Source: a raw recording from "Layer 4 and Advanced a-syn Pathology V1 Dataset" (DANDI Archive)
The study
Alpha-synuclein preformed fibrils, which seed Lewy-like aggregates, were injected into mouse primary visual cortex (V1), and neuronal calcium was imaged there in vivo. The collection follows layer 4 activity at 3-6 months after injection and, in Thy1-jRGECO1a mice such as this one, an advanced stage at 11-13 months.

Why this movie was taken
It is one spontaneous activity run of many, 12 months after injection, in a live mouse. The file does not say whether this mouse received fibrils or was a control. Two-photon imaging of jRGECO1a, a red calcium indicator in excitatory neurons that brightens when they fire; it does not label aggregates. Left: fluorescence, fixed contrast. Right: same field, rise above each pixel's 30th percentile in the clip (dF/F), black 0% to white +32%; fine speckle is noise and embossed edges are tissue motion. The clip is a 59.6 s excerpt (raw frames 1390-1989 of 3000, 10 per s), 4 raw frames averaged per frame, 150 frames about 0.4 s apart, rigidly aligned (shifts up to 4 px) and smoothed, so brief events are blurred. No bleaching correction. Scale not recorded; the picture may be rotated or mirrored. The clip was not chosen for its content and may be uneventful.

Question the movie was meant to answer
Does fluorescence change during this spontaneous run, and if so where, when and in how much of the field, as distinct from noise and tissue motion?

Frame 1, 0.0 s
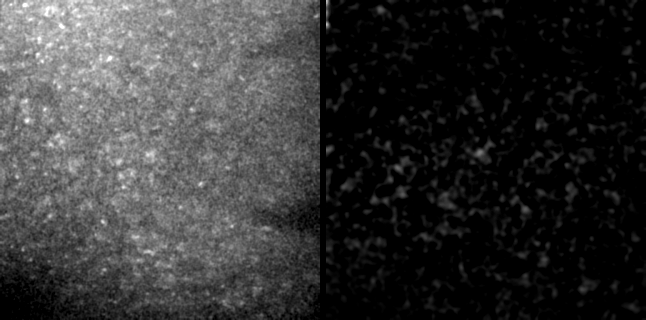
This is visual cortex in a live mouse, where excitatory neurons, their dendrites and the axons between them carry the calcium indicator jRGECO1a. When a neuron spikes, voltage-gated channels admit calcium, which binds the sensor's calmodulin domain and brightens it; pumps and buffers then clear the calcium, so a brief burst normally fades within about a second. Without a visual stimulus, recurrent cortical and thalamic input still drives firing, often in population waves shaped by arousal. The run probes this spontaneous activity at a stage when, in fibril-injected animals, alpha-synuclein aggregates could disturb synapses and excitability; this mouse's treatment is unknown.

At this moment the network looks close to its resting level. Most tissue sits near baseline in the dF/F map, with weak speckle and a slightly raised patch near the centre of the field, perhaps local neuropil or a cell, though one frame cannot separate it from noise. Resting fluorescence is mostly a diffuse haze, probably fine processes, with few clearly outlined cell bodies. The small, bright, steady-looking puncta could be processes or indicator stored in lysosomes, which jRGECO1a is known to do; they cannot be read as aggregates. Dark bands at one edge are probably shadows of overlying vessels.

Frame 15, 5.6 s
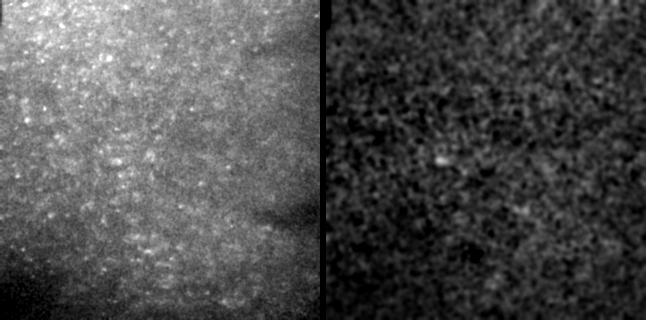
A few separate neuronal structures probably take in calcium in brief, sparse bursts, rather than the whole population firing in one sustained wave. One compact site brightens at 2.0 s and has largely faded by 2.8 s. At 3.6 s, sites near one edge, near the centre and in the lower field stand out together, then return close to baseline by 4.8 s; a different site left of centre is bright now. Rise and decay within about a second fit short spike bursts followed by calcium clearance, in small somata or dendrites cut in cross-section.

The central patch reappears at 0.8 and 3.6 s, so it is more likely a real structure than noise. Several of the puncta I called steady also brighten, so not all are inert stored indicator, though slight focus shifts could contribute.

The broad haze also rises and falls repeatedly. That could be synchronous neuropil activity, but axial motion or changing illumination could do the same.

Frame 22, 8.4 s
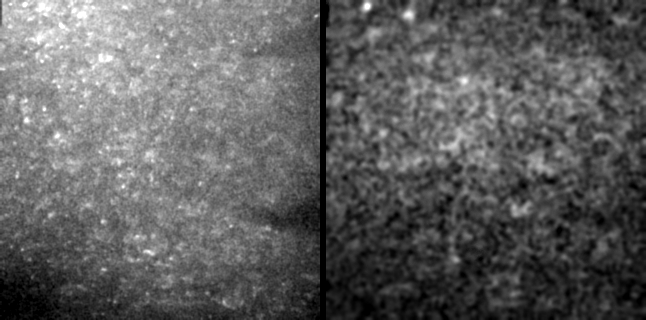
A compact neuronal structure left of centre finishes a calcium transient while the whole field brightens around it. Already bright at 5.6 s, it peaks at 6.0 s, weakens by 6.4 s and is barely distinct by 7.2 s. That roughly one-second decay fits a short spike burst followed by calcium clearance, and its rise above its own surroundings points to local spiking, although part of the 6.0 s peak is shared.

The shared part is large: fluorescence is up by about 10% in every region at 6.0 s, then subsides to about 2% by 7.6 s. A second rise of about 11% follows at 8.0-8.4 s, stronger in the upper and middle tissue than in the lower, with two puncta near the upper edge standing out. Shared input could be driving many axons and dendrites together, producing two neuropil waves about 2.4 s apart. Thin, curved processes also emerge at 8.4 s, so slight movement may add to the signal, but the resting puncta keep nearly the same layout as before the rise, which makes a large focus shift less likely.

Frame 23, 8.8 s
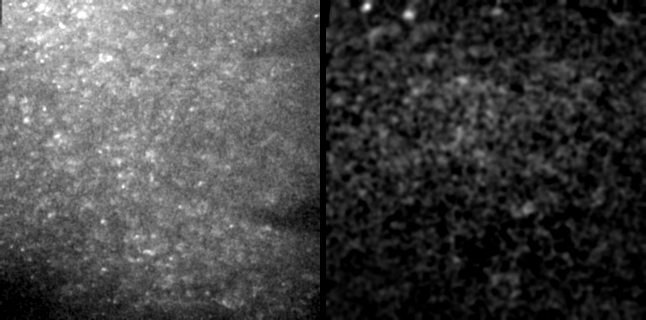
The broad rise is ending. Neuropil fluorescence falls from about 11% to 4% above baseline within about 0.4 s, leaving its strongest residue in the upper-middle tissue. If shared input produced a brief volley in many axons and dendrites, calcium extrusion and unbinding from jRGECO1a could give this decline, although so quick and widespread a fall also fits a change in illumination or brain position.

The puncta in the raw fluorescence keep largely the same arrangement before, during and after the peak. That weakens axial motion as the sole explanation, without proving a neuropil wave.

The two puncta near the upper edge stay bright while their surroundings dim. They could be boutons or dendritic segments with prolonged calcium entry, or indicator-rich structures slightly shifted into focus. A small site in the upper-middle tissue and a compact one below centre also remain, but fainter, as would be expected of decaying local transients.

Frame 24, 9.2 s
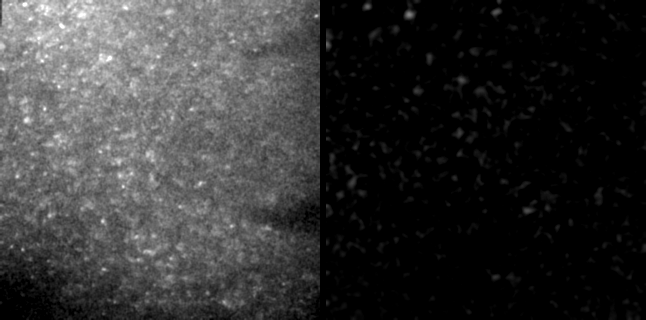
The neuropil falls quiet again. The weak residue left in the upper-middle tissue at 8.8 s is gone, and most of the field now sits at or below its baseline, so the broad rise has run down within about 0.8 s of 8.4 s. That is fast but plausible for jRGECO1a after a brief, shared volley, once calcium is pumped out and leaves the sensor. The raw puncta keep nearly the same layout while the haze disappears, which again argues against a large focus shift, but a field-wide drop in illumination is not excluded.

The two upper-edge puncta now dim too, one more than the other, so they lag the neuropil rather than staying constantly bright. Slower calcium clearance in boutons or dendritic segments would probably do this, although a small return of focus could as well. A third site along that edge and a small one in the upper-middle tissue remain faintly above their surroundings; no new transient is clear.

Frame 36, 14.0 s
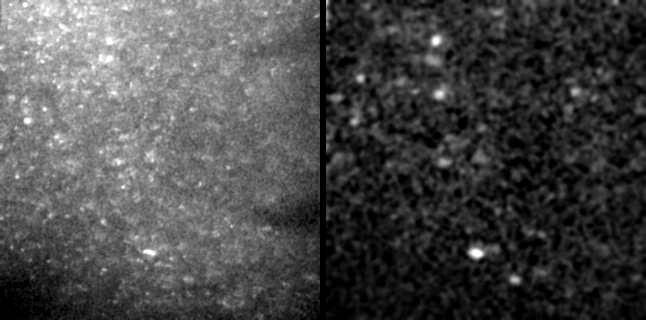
After several seconds of mostly weak activity, a scattered group of neuronal structures takes up calcium together. Between 9.2 and 13.2 s the neuropil only flickers, with slight rises at 10.0 and around 12.0-12.4 s. A few structures act alone in this period: an upper site brightens at 10.0-10.4 s, and the two upper-edge sites seen at 8.4 s rise again at 12.8-13.2 s, which makes them repeatedly active structures rather than one chance flash. By 14.0 s a compact structure in the lower field reaches one of the strongest signals so far and is obvious in raw fluorescence, where it was already faintly outlined at rest. Two sites left of centre in the upper tissue also brighten strongly, with weaker ones elsewhere.

Shared recurrent or thalamic input could have recruited this sparse group within about 0.8 s, without an equally strong neuropil wave. A neighbour of the lower structure was already weakly raised at 12.0-12.8 s, so onset may not be fully synchronous.

Some raw puncta fade as others brighten, so a small focus shift could explain certain weaker sites. Decay in place, without a return of the earlier puncta, would favour spiking.

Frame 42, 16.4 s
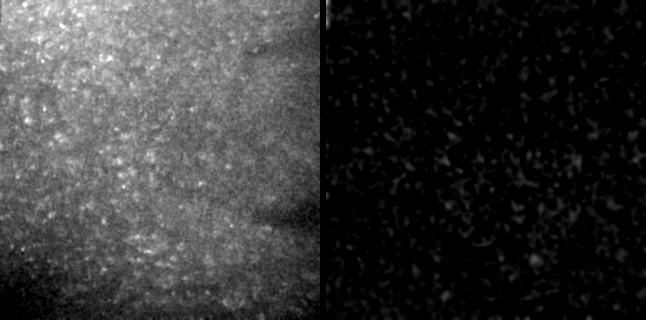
The neurons recruited at 14.0 s clear their calcium at different rates, and the field then passes through a weak, diffuse rise back to its baseline. The compact lower structure stays strong at 14.4 s, weakens by 14.8 s and has lost most of its signal by 15.2 s. The uppermost bright site is gone by 14.8 s, while one farther toward the side edge persists. Staggered decay in place favours separate spike bursts, with differing spike number or calcium extrusion, over a single focus shift.

At 15.2-15.6 s neuropil brightens in the upper and middle tissue, by about 5-7% on the side away from the vessel shadows and hardly at all on the shadowed side, with a new compact site within it. This could be a regional volley of synaptic and axonal activity. By 16.4 s the signal has settled about 1% below baseline over roughly two-thirds of the field. The edge of a vessel shadow looks sharper, so slight tissue displacement may contribute, but the change is small and the puncta keep their layout. It reads as a return to rest, not as an unusual silencing of the neurons.

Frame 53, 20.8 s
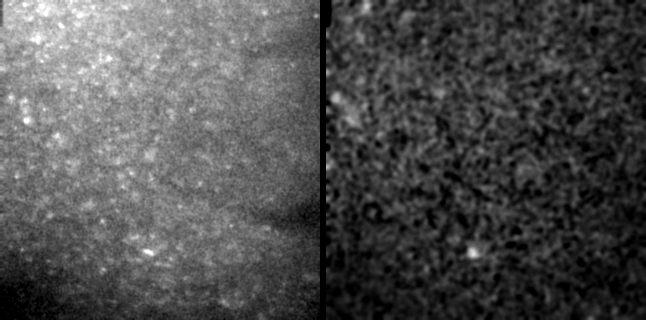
A few neuronal structures probably burst again while the surrounding neuropil stays low. By 18.0 s the compact lower structure, probably the one active at 14.0 s, regains calcium together with a site near the side edge and weaker ones above and near the middle. The raw puncta keep their layout and most of the field is at or below baseline, so local spiking explains this better than a focus shift or brighter illumination. Decay is again staggered: the uppermost site fades by 18.4 s and the side-edge site stays bright then, while the lower structure declines only partly, losing about a third of its rise over its surroundings by 20.0 s.

The lower structure is strong again at 20.8 s, its rise renewed before it had decayed, which suggests repeated bursting, with a second site brightening beside the earlier side-edge one. The haze rises at 19.2 s, falls by 20.0 s and returns at 20.8 s. This last rise is suspect as a neuropil wave: resting puncta lose about a tenth of their contrast and the alignment shifts, so brain movement probably contributes, perhaps also to the side-edge signal.

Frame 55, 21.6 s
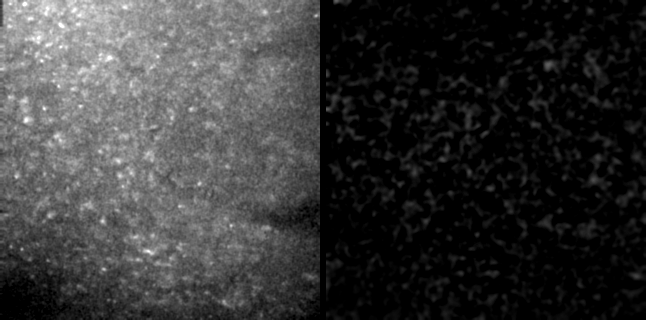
The recruited structures lose their signal as the field returns to its baseline. Between 20.8 and 21.2 s, while the raw puncta keep much the same layout, the compact lower structure dims but stays visible. One side-edge site weakens clearly while its neighbour hardly changes before fading by 21.6 s. This staggered fading in place fits calcium being pumped out after separate bursts. A small site in the upper tissue, away from that edge, rises at 21.2 s and is still faintly above its surroundings at 21.6 s, so it may be a weak, later transient.

The last step is shared with the tissue around: by 21.6 s neuropil has dropped from about 6% above baseline to baseline, with about half the field on either side of it. Many puncta regain the contrast they lost at 20.8 s, so a return of focus or brain position probably adds to the fall. The lower structure nevertheless loses most of its excess over its immediate surroundings, so part of its loss is its own. This strengthens the suspicion that the broad rise at 20.8 s was partly movement.

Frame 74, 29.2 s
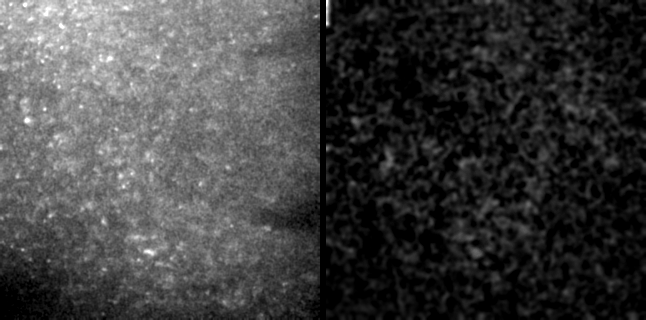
The network stays mostly near its resting level, with a few small structures active intermittently and no population wave. A compact site in the lower-middle tissue is weakly raised from about 22.4 s, strongest at 25.6 s and no longer distinct by 26.8 s, while most neuropil stays dark. This probably reflects repeated spiking in one neuron or dendrite. Two sites near the upper edge brighten at 25.2-25.6 s and are lost by 26.8 s. The upper site suspected at 21.2-21.6 s stands out again at 24.0 s, so it is more likely a real structure than noise. At 28.4-28.8 s the bright punctum near the edge opposite the vessel shadows gives one of the clearest transients of this period; neuropil is then at or below baseline, so local calcium entry is the likely cause.

Neuropil rises by only about 3% at 24.4 s and 2% at 29.2 s, with returns to baseline between, as weak shared input or slight movement could produce. The brightest resting structure in the lower field rises modestly over its surroundings at about 23.2, 25.2-25.6 and 27.6-29.2 s. Because the puncta layout is stable throughout, low-level, repeated firing explains this better than movement.

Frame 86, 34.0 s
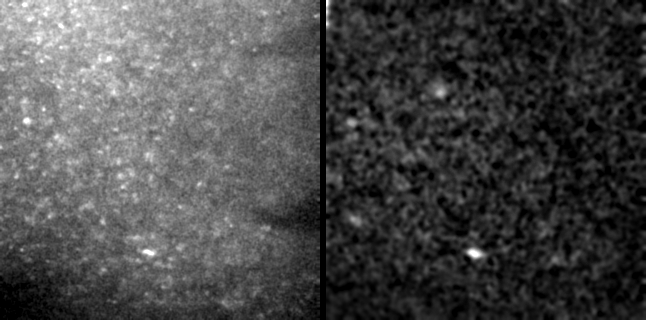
A few neurons or dendrites resume bursting after a field-wide trough at 30.0 s. The brightest resting structure in the lower field rises modestly at 31.6 s, peaks at 32.4 s, weakens by 33.2 s and brightens again at 34.0 s. A second rise before full decay suggests fresh calcium entry from renewed spiking. This makes low-level firing a likelier reading of its faint signal at 28.0-29.2 s, though movement then is not excluded.

A second site, left of centre in the upper tissue, is faint and elongated at 32.4 s, peaks at 33.2 s and fades in place by 34.0 s. Its peak comes while nearby neuropil is near or below baseline, so local spiking explains it better than brighter illumination. Two weaker sites beyond the lower structure appear at 33.2 s and are no longer distinct at 34.0 s, when two others stand out near the side edge.

The diffuse rise at 31.6-32.4 s is less secure as neuropil activity: the puncta soften and smear by 32.4 s, so brain movement probably contributes.

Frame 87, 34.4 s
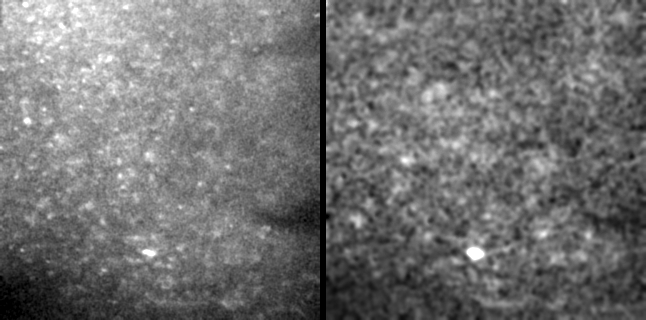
The lower neuron or dendrite keeps its calcium high as signal rises through the whole surrounding neuropil, from about 5% to 15% above baseline within 0.4 s. Its site is brighter and broader in dF/F than at 34.0 s, but its excess over its immediate surroundings hardly changes, so nearly all of the extra brightness comes from the shared rise. The second burst is being sustained, with no clear sign of stronger firing.

The shared rise could be a synchronous volley in axons and dendrites, and new small sites left of centre and beyond the lower structure, which gain on their own surroundings, may be processes recruited with it. The main raw puncta keep their layout and contrast, which argues against a large focus shift and also against a simple increase in illumination, since that would have brightened them in proportion. A faint curved line emerges near the lower edge, so slight movement may contribute.

The upper site left of centre now shows two adjoining lobes instead of simply fading. A neighbouring process may have become active, or the same structure may have shifted slightly.

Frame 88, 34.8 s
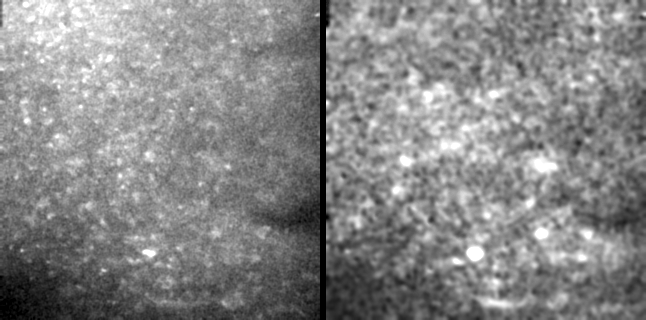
The neuropil reaches the strongest field-wide rise so far: fluorescence stands about 21% above baseline, with every region up by about 19-25%. Within it, several separate neurons or dendrites take up calcium within 0.4 s. The site beyond the lower structure gains most over its own surroundings, and sites left of centre and toward the vessel-shadowed side strengthen in place. A site right of centre, with a small adjoining lobe, looks very strong but owes more than half of its brightness to the haze. The lower structure stays strongly raised without a further rise of its own. The faint signals at 34.4 s suggest building spike bursts, probably recruited by shared recurrent or thalamic input.

A volley through many axons and dendrites could explain the haze. Resting puncta gain only about 4% in contrast while the tissue around them gains about 19%, which is not what brighter illumination would do. Movement probably adds to it: the curved line near the lower edge sharpens into a bright process, some puncta dim or change, and the alignment shifts. The strongest compact sites remain more convincing as spiking than that curved process; decay in place would support this.

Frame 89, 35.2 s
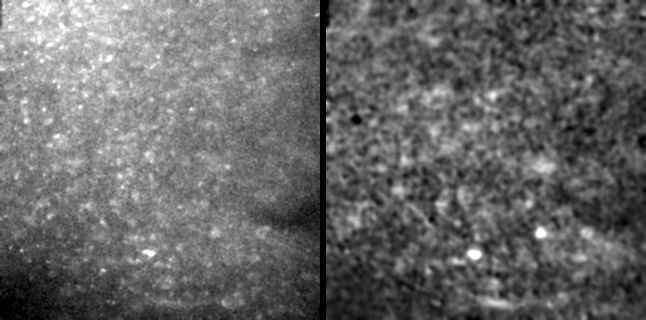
The shared neuropil signal begins to fall, from about 21% to 13% above baseline in 0.4 s, while the recruited structures diverge. The site beyond the lower structure still gains on its surroundings, and the lower structure and the main part of the site right of centre hold theirs, so their apparent dimming is the loss of the shared haze. The strongest site left of centre and the small lobe beside the right-of-centre site lose signal of their own. Such divergence at fixed places supports separate spike bursts, with the persistent sites probably firing longer or more recently.

Calcium clearance after a brief volley could explain the neuropil's fall, but movement probably contributes: the layout of the resting puncta now differs from its usual arrangement across the field, one upper punctum drops well below its baseline as its raw signal weakens, and the upper tissue looks streaked. Faint ring-like outlines below centre could be somata with indicator-free nuclei, newly in focus or emerging from the haze. The curved process near the lower edge persists as clearly over its surroundings as before, and remains ambiguous.

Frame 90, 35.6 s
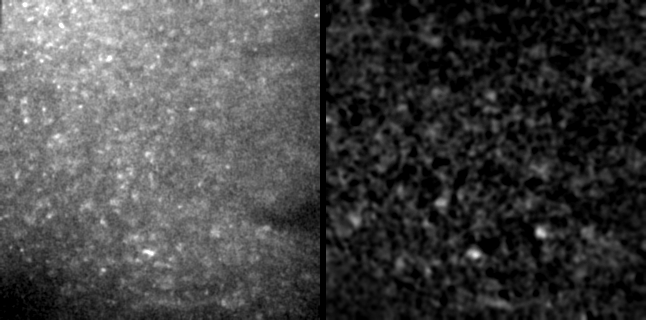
The neuropil completes its fall, to about 3-4% above baseline, and most of the recruited structures clear their calcium with it. The sites left of centre and right of centre now lose signal over their own surroundings, and the right-of-centre site is barely distinct. The lower structure and the site beyond it look much dimmer, but their excess over their surroundings falls only slightly, so most of that drop is the departing haze. They remain the clearest signals, as expected of bursts that outlast the others. Decay at fixed sites over two steps supports the earlier spiking interpretation.

The field has not sunk into a trough: only about a tenth of it lies below baseline. The haze therefore collapsed from its 34.8 s peak in about 0.8 s, quick but plausible for jRGECO1a after a shared volley, since cells in Thy1-jRGECO1a mice lose half their response in 0.11-0.18 s (PMC6181368). A movement that is now reversing would look similar.

One ring-like outline below centre has mostly gone and its neighbour is reduced to a compact spot, weakening my suggestion that they were somata. The curved process near the lower edge fades with the haze and remains unresolved between activity and movement.

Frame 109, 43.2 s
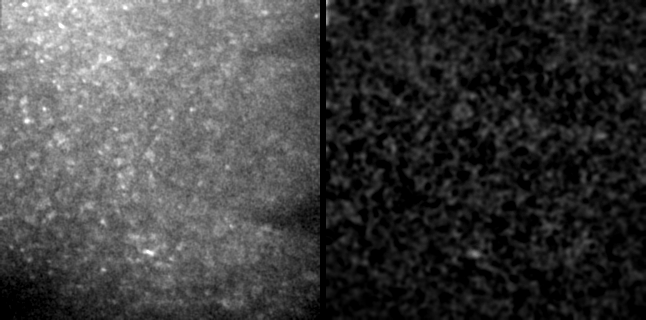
One neuron or dendrite, the brightest resting structure in the lower field, probably keeps firing while the network around it stays near or below baseline. Its calcium signal remains raised at 36.8 and 38.0 s, peaks at 38.8-39.2 s, is weaker but clear at 40.8 and 42.0-42.4 s, and is faint by 43.2 s. The renewed peak and long persistence suggest repeated bursts rather than one slow decay. At 39.6-40.0 s almost the entire field dips to about 5-6% below baseline, yet this site keeps most of its excess, so a shared brightness rise cannot explain it. The resting puncta are slightly displaced from about 35 to 38 s, which could add to the earlier part, but they are back near their usual layout by 40 s while the signal continues.

The site beyond it has faded by 36.8 s and returns weakly at 38.8-39.2 s, when a site near the edge opposite the vessel shadows also brightens and lasts to about 40.8 s. Some shared input is possible.

By 43.2 s the neuropil rises slightly. A faint ring in the upper-middle tissue could be a soma, but puncta soften and other rings emerge in the raw fluorescence, so a focus shift may contribute.

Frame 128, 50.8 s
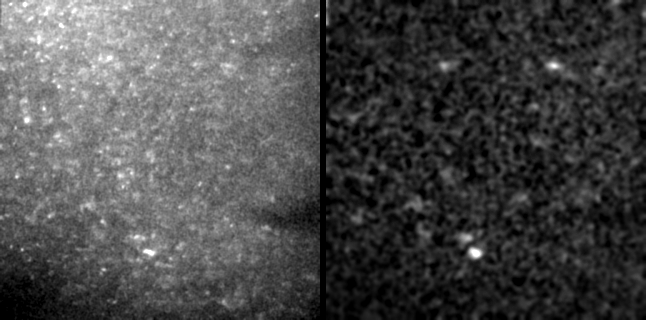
The brightest resting structure in the lower field regains calcium after its partial dip at 43.2-43.6 s and reaches its strongest signal so far, probably through renewed firing of one neuron or dendrite. It climbs through 44.0 s to a peak at 44.4-44.8 s and stays strong in every frame through 50.8 s. In Thy1-jRGECO1a mice, responses fall by half in 0.11-0.18 s (PMC6181368), so an elevation this long means calcium entry must be renewed, or clearance here is unusually slow. The resting puncta are again slightly displaced at about 44.4-47.6 s, which could lift the early part. At 48.0-48.4 s, however, nearly all the neuropil drops to about 4-6% below baseline, and by 48.8 s the puncta are back near their usual layout, yet this site stays well raised, so neither shared brightness nor displacement can account for all of it.

Other structures join only intermittently. The site beyond it, toward the vessel-shadowed side, rises at 44.8-46.0 s and is lost by 46.8 s, during a neuropil rise of about 7% at 44.8-45.2 s. An immediate neighbour of the lower structure is distinct from 50.0 s, and at 50.8 s two upper sites brighten, perhaps through shared input.

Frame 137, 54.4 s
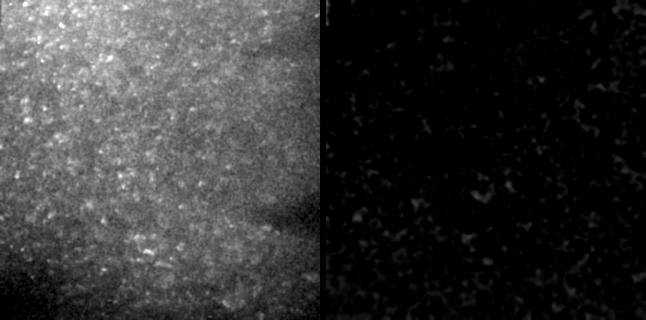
The long calcium elevation in the brightest lower structure ends. It stays strong through 52.8 s, weakens at 53.2 s and keeps falling, losing more than half of its excess over its surroundings by 54.4 s, while the neuropil first rises slightly and the raw puncta keep their layout. A shared brightness fall therefore cannot explain the loss. The decline takes about 1.6 s, slower than a single response of this indicator but much shorter than the elevation itself, so the long signal probably came from renewed firing that tapered off.

Other neurons or processes act at different times. The stronger upper site fades over 51.2-53.6 s, one near the centre is bright at 52.0-52.4 s and much weaker by 53.2 s, and a resting punctum near the edge opposite the vessel shadows peaks at 52.4-53.2 s and is weaker by 53.6 s. This staggering favours sparse, independent bursts over a population wave.

At 54.4 s about three-quarters of the field drops below baseline, by 2-3% on average. The puncta keep their layout and contrast, so a focus shift is not needed to explain it; lower neuropil activity, illumination or blood absorption are possible, and the dip does not show silencing.

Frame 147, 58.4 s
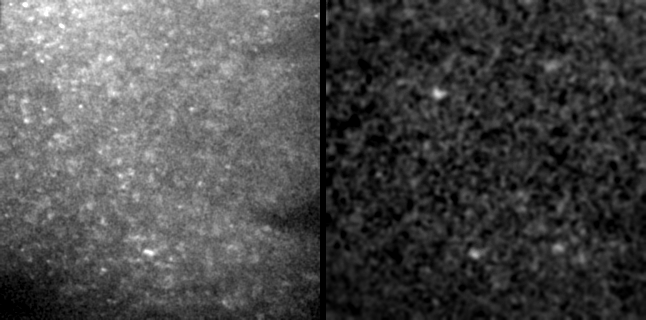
Neurons or processes that share no obvious wave resume brief calcium entry at a few sites, including the brightest lower structure, whose long signal ended around 54.4 s. That structure rises again at 55.2 s, is indistinct by 56.0 s, and is clear once more at 58.4 s, so its long firing episode probably gave way to short bursts. At 58.4 s an upper site left of centre is the strongest, with another in the lower field on the vessel-shadowed side. Both have risen since 57.6 s. This lower-field site lies apart from the one that lit with the lower structure at 34.8 s, which stays at baseline now, so the coincidence is not a repeat of that pairing. Weaker sites on both sides at 56.4 s are no longer distinct by 57.2 s.

Neuropil rises by about 4% at 56.4 s, sinks through 57.6 s, and rises by about 5% across nearly the whole field at 58.4 s. Puncta soften slightly as the haze returns, so a small focus change may contribute. The compact sites stand well above this shared rise, making local spiking the likelier explanation for them.

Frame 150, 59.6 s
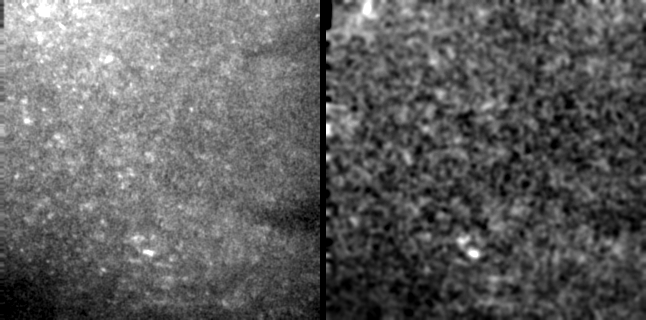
The brightest lower neuron or dendrite keeps taking in calcium as the other sites recruited at 58.4 s clear theirs. The site on the vessel-shadowed side of the lower field weakens by 58.8-59.2 s and is lost by 59.6 s, while the upper site left of centre peaks at 58.8 s, weakens at 59.2 s and is only weakly distinct at 59.6 s. This decay in place supports brief spiking, and the different courses give no sign that the two lower-field sites share more than their onset. An immediate neighbour of the brightest structure emerges from 58.8 s and strengthens; one in nearly the same place was active at 50.0-50.8 s, so it is probably an adjoining process recruited again, though slight displacement could contribute.

At 59.6 s the whole field brightens to about 11% above baseline, with a strong upper-edge signal. A shifting, jagged alignment edge and softer puncta make this unsafe to call a neuropil wave; the coarser noise is only the weaker averaging of the clip's last frame.

Across the clip, local activity is sparse, intermittent and dominated by one lower structure; field-wide changes remain unresolved between neuropil activity and movement, and say nothing certain about synuclein pathology.

